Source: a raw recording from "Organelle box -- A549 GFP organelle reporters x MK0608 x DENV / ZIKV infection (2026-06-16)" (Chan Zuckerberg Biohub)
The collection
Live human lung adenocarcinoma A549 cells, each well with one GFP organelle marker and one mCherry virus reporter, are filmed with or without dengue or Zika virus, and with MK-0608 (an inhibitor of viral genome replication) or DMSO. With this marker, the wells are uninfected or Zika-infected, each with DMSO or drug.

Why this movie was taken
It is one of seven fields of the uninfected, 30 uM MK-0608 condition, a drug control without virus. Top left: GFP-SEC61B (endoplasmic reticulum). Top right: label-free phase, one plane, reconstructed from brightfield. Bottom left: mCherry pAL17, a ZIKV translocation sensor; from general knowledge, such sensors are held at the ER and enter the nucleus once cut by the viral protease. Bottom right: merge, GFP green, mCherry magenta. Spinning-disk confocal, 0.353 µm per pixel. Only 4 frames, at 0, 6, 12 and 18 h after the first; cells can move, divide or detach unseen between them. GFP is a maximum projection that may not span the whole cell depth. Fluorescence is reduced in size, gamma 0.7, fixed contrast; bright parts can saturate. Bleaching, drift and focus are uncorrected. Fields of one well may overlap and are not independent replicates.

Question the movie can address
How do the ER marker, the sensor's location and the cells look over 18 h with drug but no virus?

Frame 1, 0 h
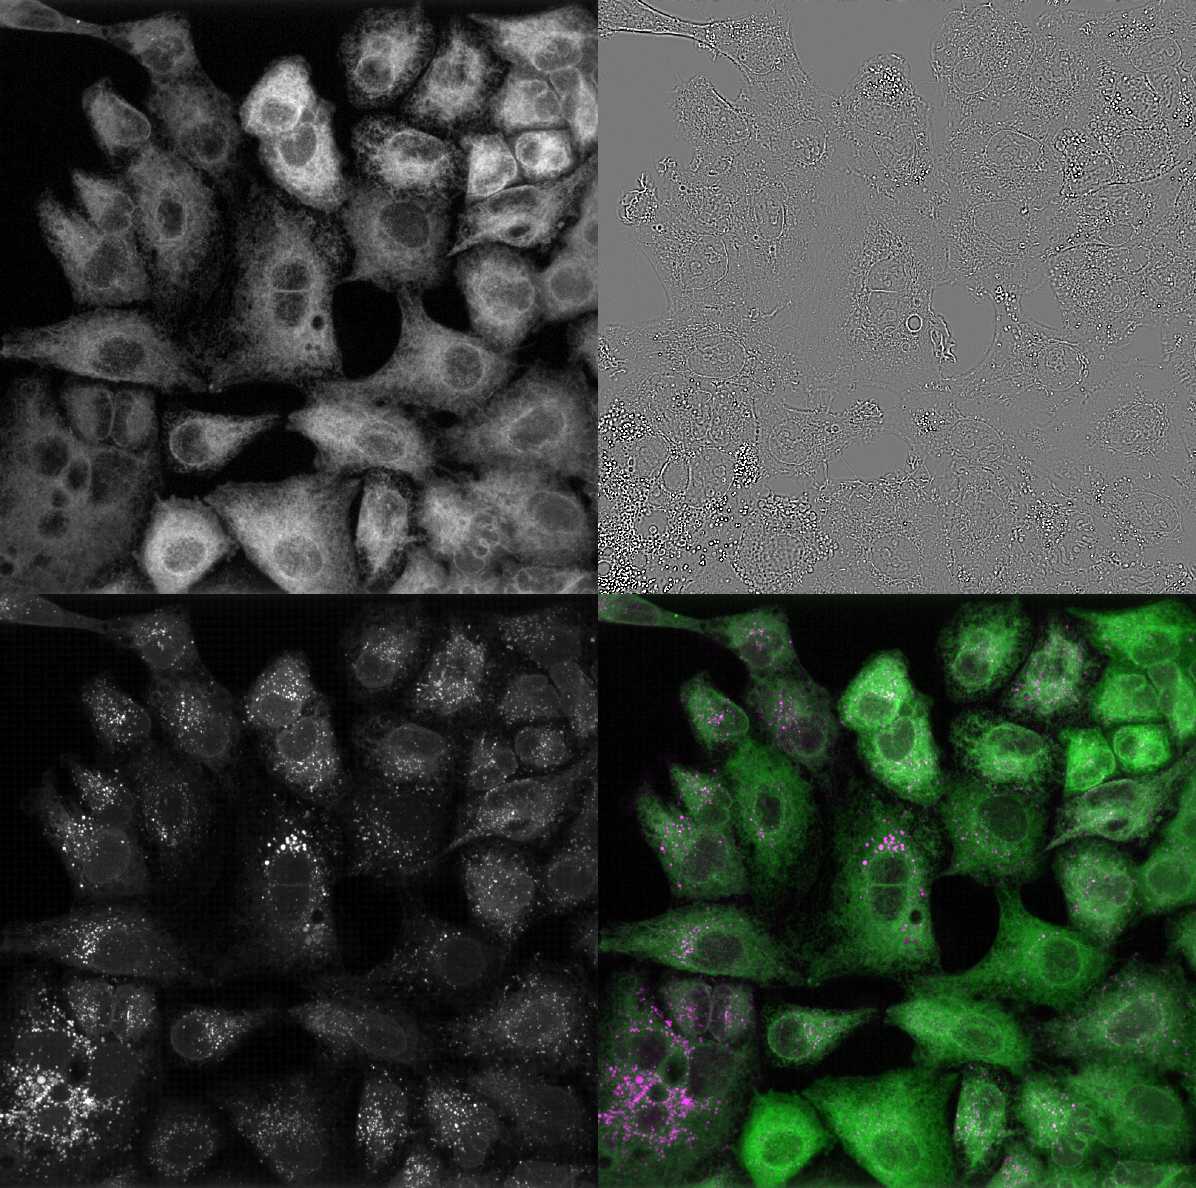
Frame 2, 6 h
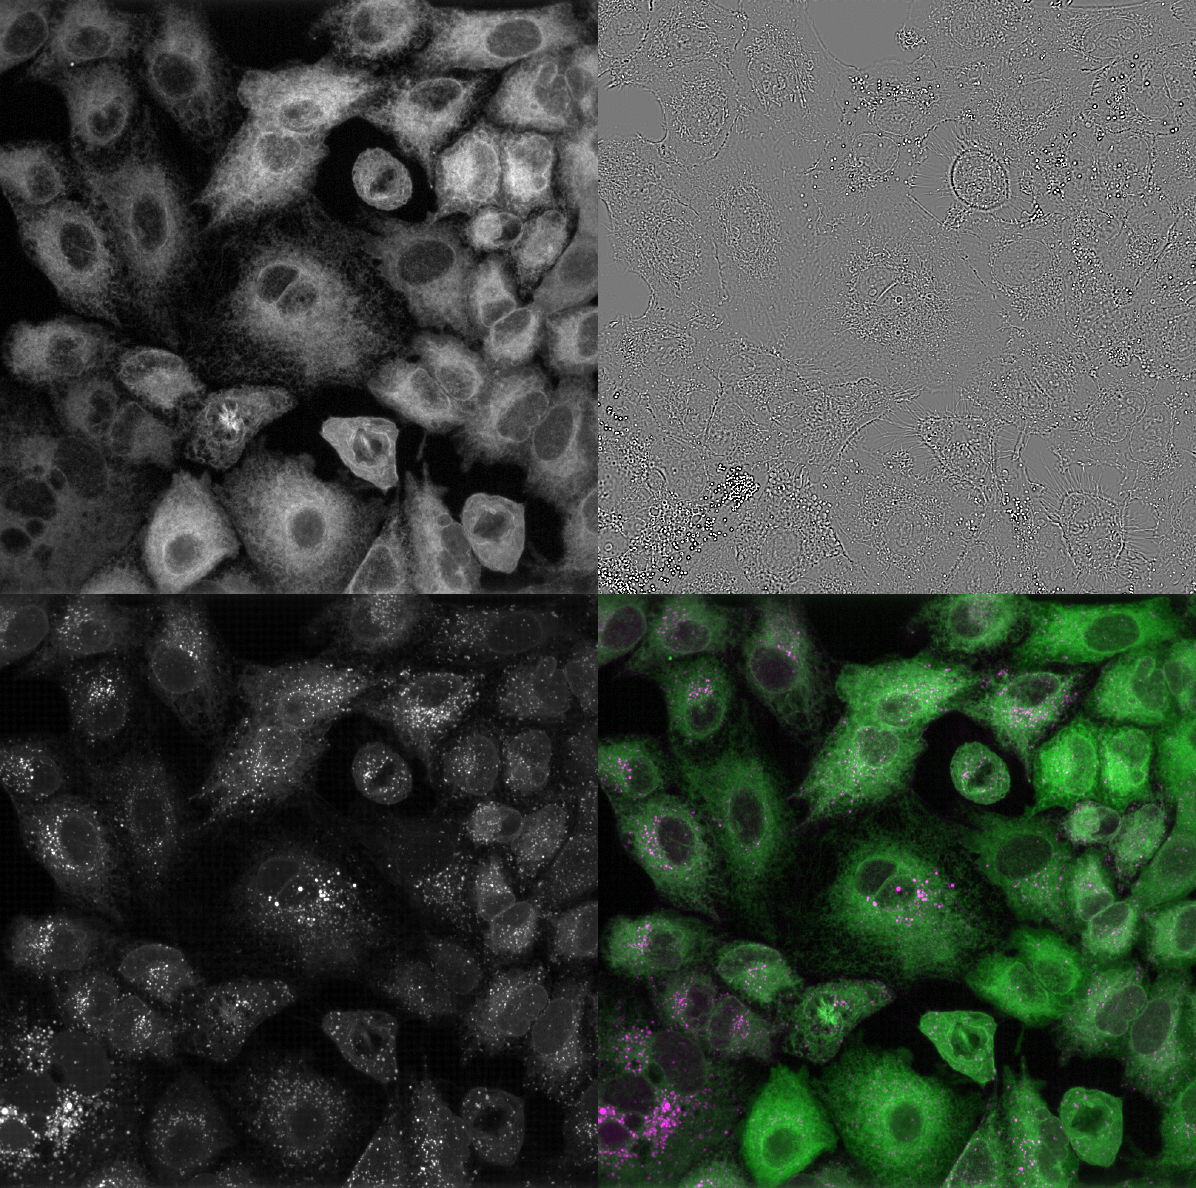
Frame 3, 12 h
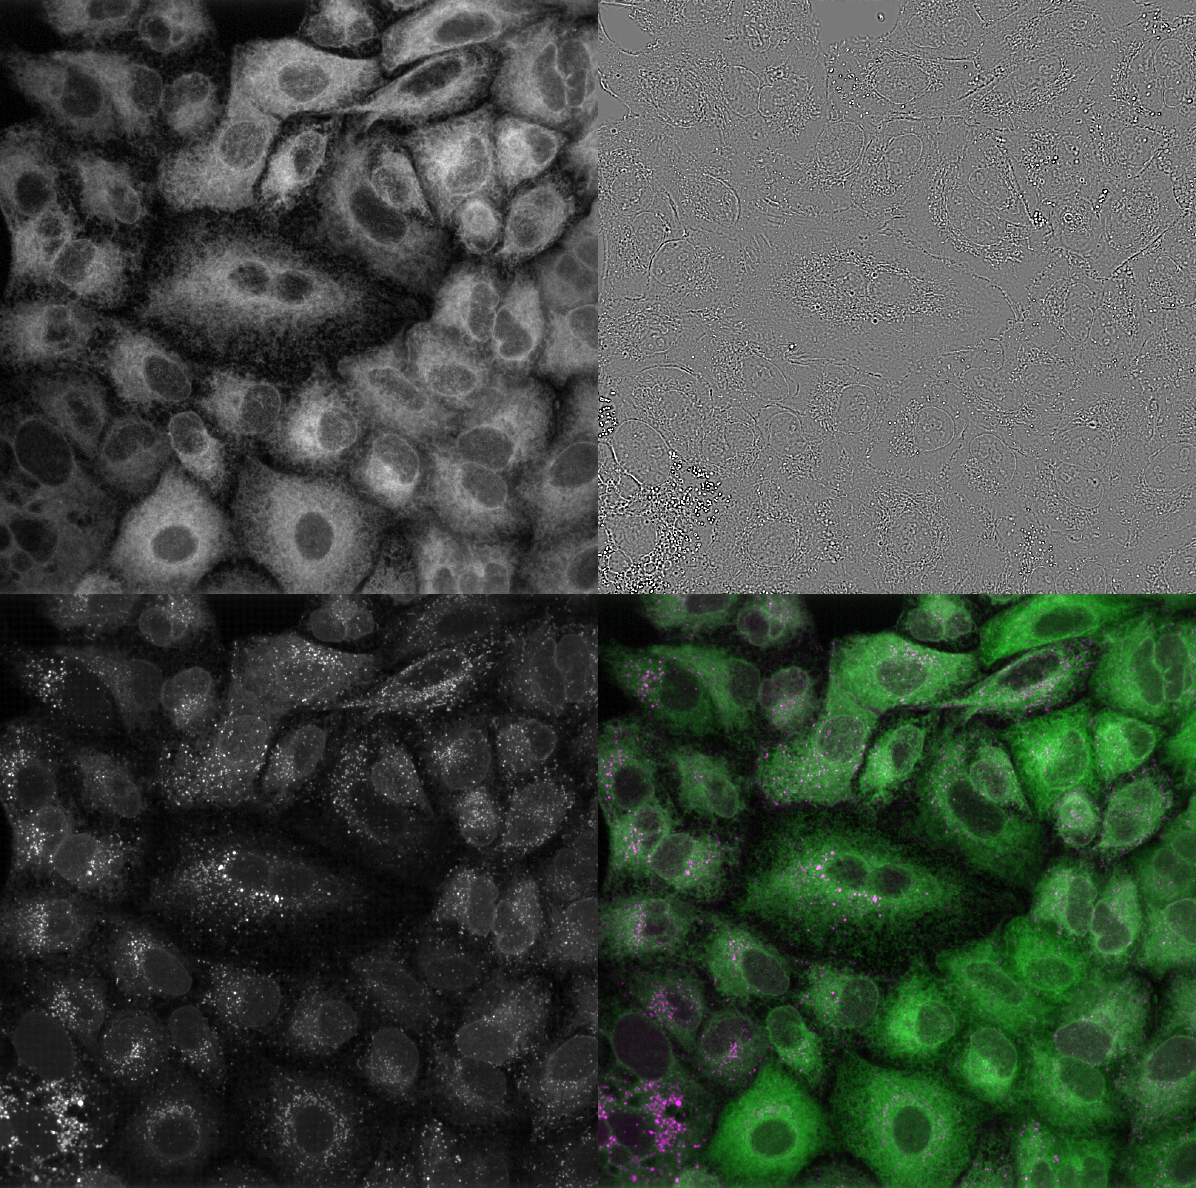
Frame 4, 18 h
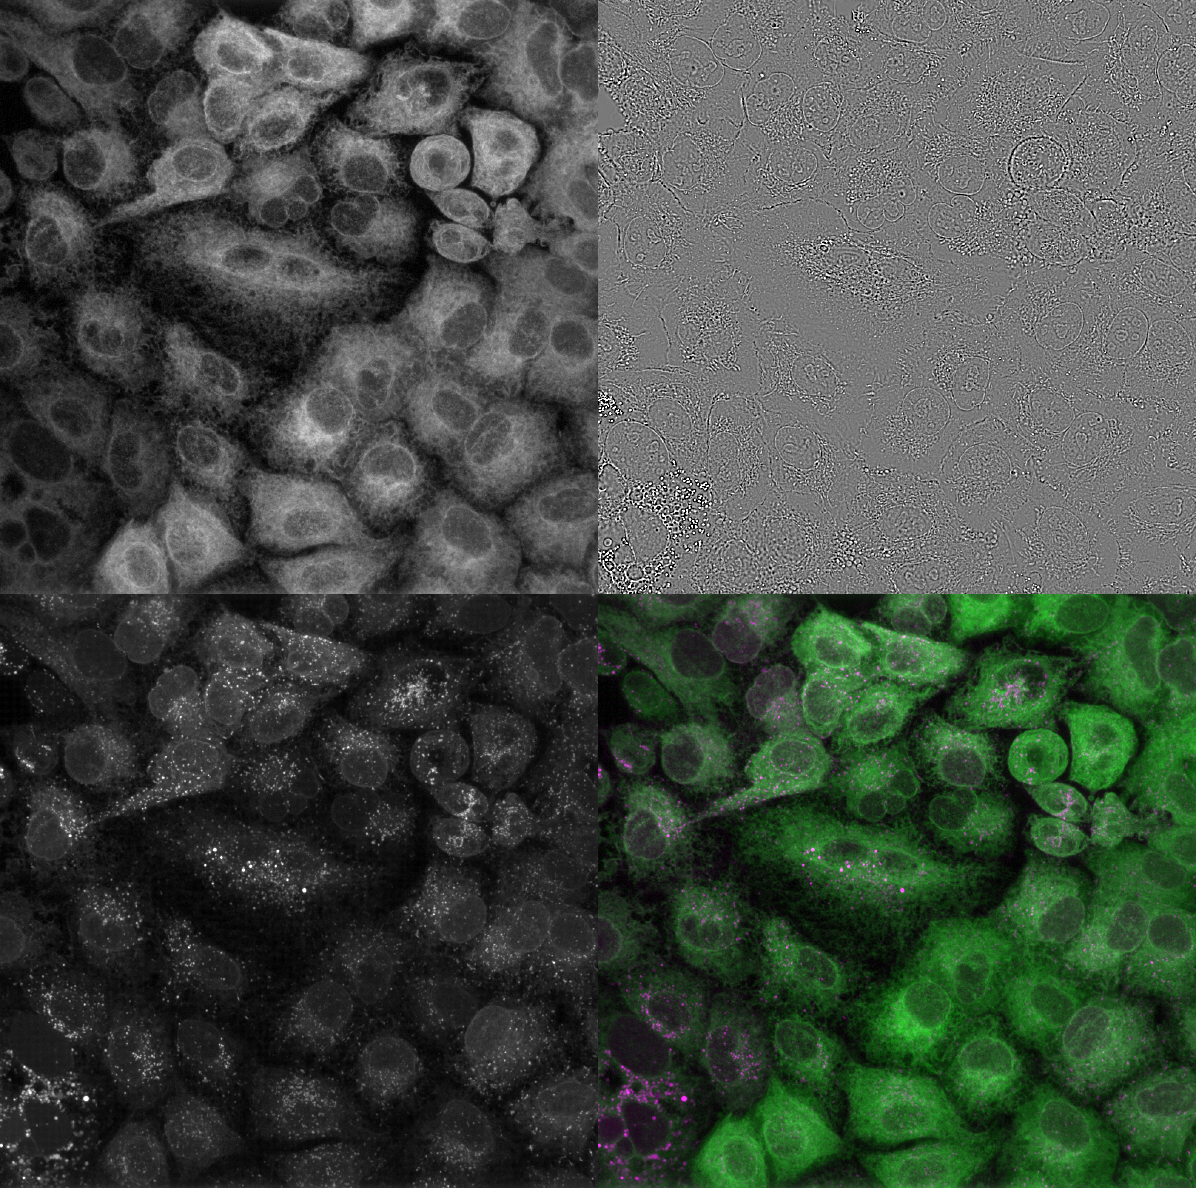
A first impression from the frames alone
Star-like ER aggregate in a cell without a clear nucleus. Seen: SEC61B gathers into radiating bright spikes in an irregular cell that has sensor puncta but no clear nuclear rim and is not rounded. By 12 h no such aggregate is present in that region. Established: ER can collect around spindle poles in mitosis, and overexpressed ER membrane proteins can form organised smooth ER. Inference: this could be an abnormal or monopolar mitosis, a microtubule-aster-organised ER, reversible stacked ER caused by SEC61B or sensor overexpression, or a stressed cell. Its disappearance does not distinguish recovery from division, migration or loss.

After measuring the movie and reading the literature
Starburst of cell membrane, probably early cell division
In one uninfected cell the endoplasmic reticulum was gathered into a bright starburst at a single time point, and six hours later two normal-looking cells of matching colour balance stood on either side of that spot, so it was probably caught in early division, though its star was far stronger than in the other dividing cells measured.

At 6 h one small cell in this uninfected, drug-treated field holds a starburst of endoplasmic reticulum (ER). It is real: unsaturated, about 9 um across, about 2.9 times brighter than the surrounding cell, several rays, a dark dot in the middle. The diffuse sensor shows the same star, more than bleed-through alone would give.

The tests that would settle its nature, DNA, tubulin or centrosome labels, the raw z-stack, or minutes-scale imaging, are not available. One measurement cuts against an ordinary mitosis: none of 11 other mitotic-looking cells, across the main movie and five others, has such a focus (1.22-1.65 against 3.23). Those cells are of mixed stages, and few look like early prometaphase, when radial ER is expected, so a brief stage caught by luck remains possible.

Still, early mitosis is the best reading, at about 65%. The apparent precursor at 0 h has a closed nuclear rim. At 6 h a ring fit that succeeds on 3 of 3 interphase nuclei finds none around the star, only broken arcs and dark blobs. At 12 h two cells with intact nuclei stand there. Among all 21 pairs of seven nearby cells, this pair is the best match to the star cell both in position and in colour, meaning the ratio of sensor to ER marker. That ratio is 0.276 in the precursor, 0.253 in the star cell and 0.267 and 0.233 in the later two; other neighbours are 0.13-0.16, 0.33 or 0.55. Position alone is weak: another pair fits nearly as well, and drift is not uniform. The upper-left neighbour's colour spread overlaps. So the disappearance, which the first reader thought uninformative, leans towards division, but lineage across 6 h is inferred, about 60%.

The rivals are an abnormal monopolar mitosis, an interphase cell with ER at the centrosome and a lobed nucleus, stacked ER from overexpression, and stress. Lobed-nucleus cells in the DMSO control A4_6 have the next strongest foci (1.57, 2.01) but clear rims around each lobe. The star cell's marker level is modest, which speaks against overexpression. The maximum projection could place a pole above or below the chromosomes at the apparent centre. Infected, drug-treated cells at 18 h carry solid ER masses beside intact nuclei, which look different. One event cannot be tied to MK-0608.

The record has no paper. The nearest paper opened, PMC13337110, reports a radial ER network around centrosomes in human early mitosis, but no obvious prometaphase enrichment of calnexin or KDEL. What is left as new is only the strength of a general ER marker at one focus in one cell. Low interest.

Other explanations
1) Monopolar or otherwise abnormal mitosis, about 12%. For: single focus, ring of dark blobs, focus far stronger than in 11 of 11 comparison mitoses. Against: a lasting monopolar arrest would not readily give two colour-matched mononucleate cells. A transient monopolar stage before pole separation belongs to the main explanation.
2) Interphase cell with ER focused at the centrosome and a lobed or fragmented nucleus, about 10%. For: two flower-nucleus cells in A4_6 have the next strongest foci (1.57, 2.01). Against: their lobes have clear rims in both channels; the star cell has no closed rims.
3) Stacked ER or Sec61-beta/microtubule bundling from overexpression, about 6%. For: bundling is known for small-tag Sec61-beta (PMC6019657). Against: a large N-terminal RFP tag prevents it there (the tag position here is not stated); the star cell's GFP (0.181) is below the neighbouring mitotic cell (0.345) and bottom cell (0.285); rim missing.
4) Stressed or dying cell, about 5%. For: irregular outline, coarse ER with holes at lower left. Against: no debris, and cells at the site go from one to two. Loss plus two immigrant cells is not excluded.
5) Drug effect, about 1%, untested: one cell, one well.
6) Artefact, about 1%: unsaturated, seen in both channels, bleed-through insufficient. Maximum projection can, however, overlay a pole lying above or below the chromosomes and make it look central; it could shape the star but not add the brightness seen nowhere else.
ZIKV+drug field D4_2 frame 4 has compact bright ER masses in many cells, solid and beside intact nuclei, a different appearance.

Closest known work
Nearest: PMC13337110 (passages opened). Human cells entering mitosis form a radial pericentrosomal tubular ER network; RTN4 there peaks in prometaphase (CDK1, Rab11, dynein). Same: radial ER focus, early mitosis. Differs: calnexin and a KDEL marker showed no obvious enrichment around centrosomes in prometaphase, calnexin only in metaphase; here SEC61B is about 2.9x at one focus. SEC61B and A549 did not appear in the passages read. Left as new: only the strength of a general ER marker at one focus, in one cell.
PMC9066052 (passages opened): GFP-Sec61-beta in mitotic RPE-1 cells; membrane-free spindle zone with ER packed outside, misaligned chromosomes wrapped in ER. Same marker; no single star in passages read.
PMC6019657 (passages opened): Sec61-beta binds and can bundle microtubules; prevented by a large N-terminal tag.
PMC6713755, PMC4554919, PMC10690056 (abstracts only): ER concentrates at spindle poles or centrosomes in Drosophila; Rab1 disruption increases it.
PMC8430881, PMC2737311 (abstracts only): overexpression-induced stacked ER, the rival.

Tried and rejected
The bright-and-textured ranking mostly finds specks, edges and blebs, so it supports rarity only by eye. The first focus ratio gave 4.39 for a rounded mitotic control because its ring included empty background; restricting it to in-cell pixels gives 1.56 for that cell and 3.23 for the star. Midpoint position alone was rejected as lineage proof: a second pair lies at 6.7 px, and local shift estimates disagree from (0.25,0.5) to (14,7.5) px, one failing outright. The ring fit is positive on 3 of 3 interphase nuclei but reaches 0.76 on two mitotic controls, so it supports only the absence of a closed rim. Bleed-through tested: cannot explain all the mCherry star. The link to the drug was dropped. Searches for a published monopolar ER star in human cells found no match.

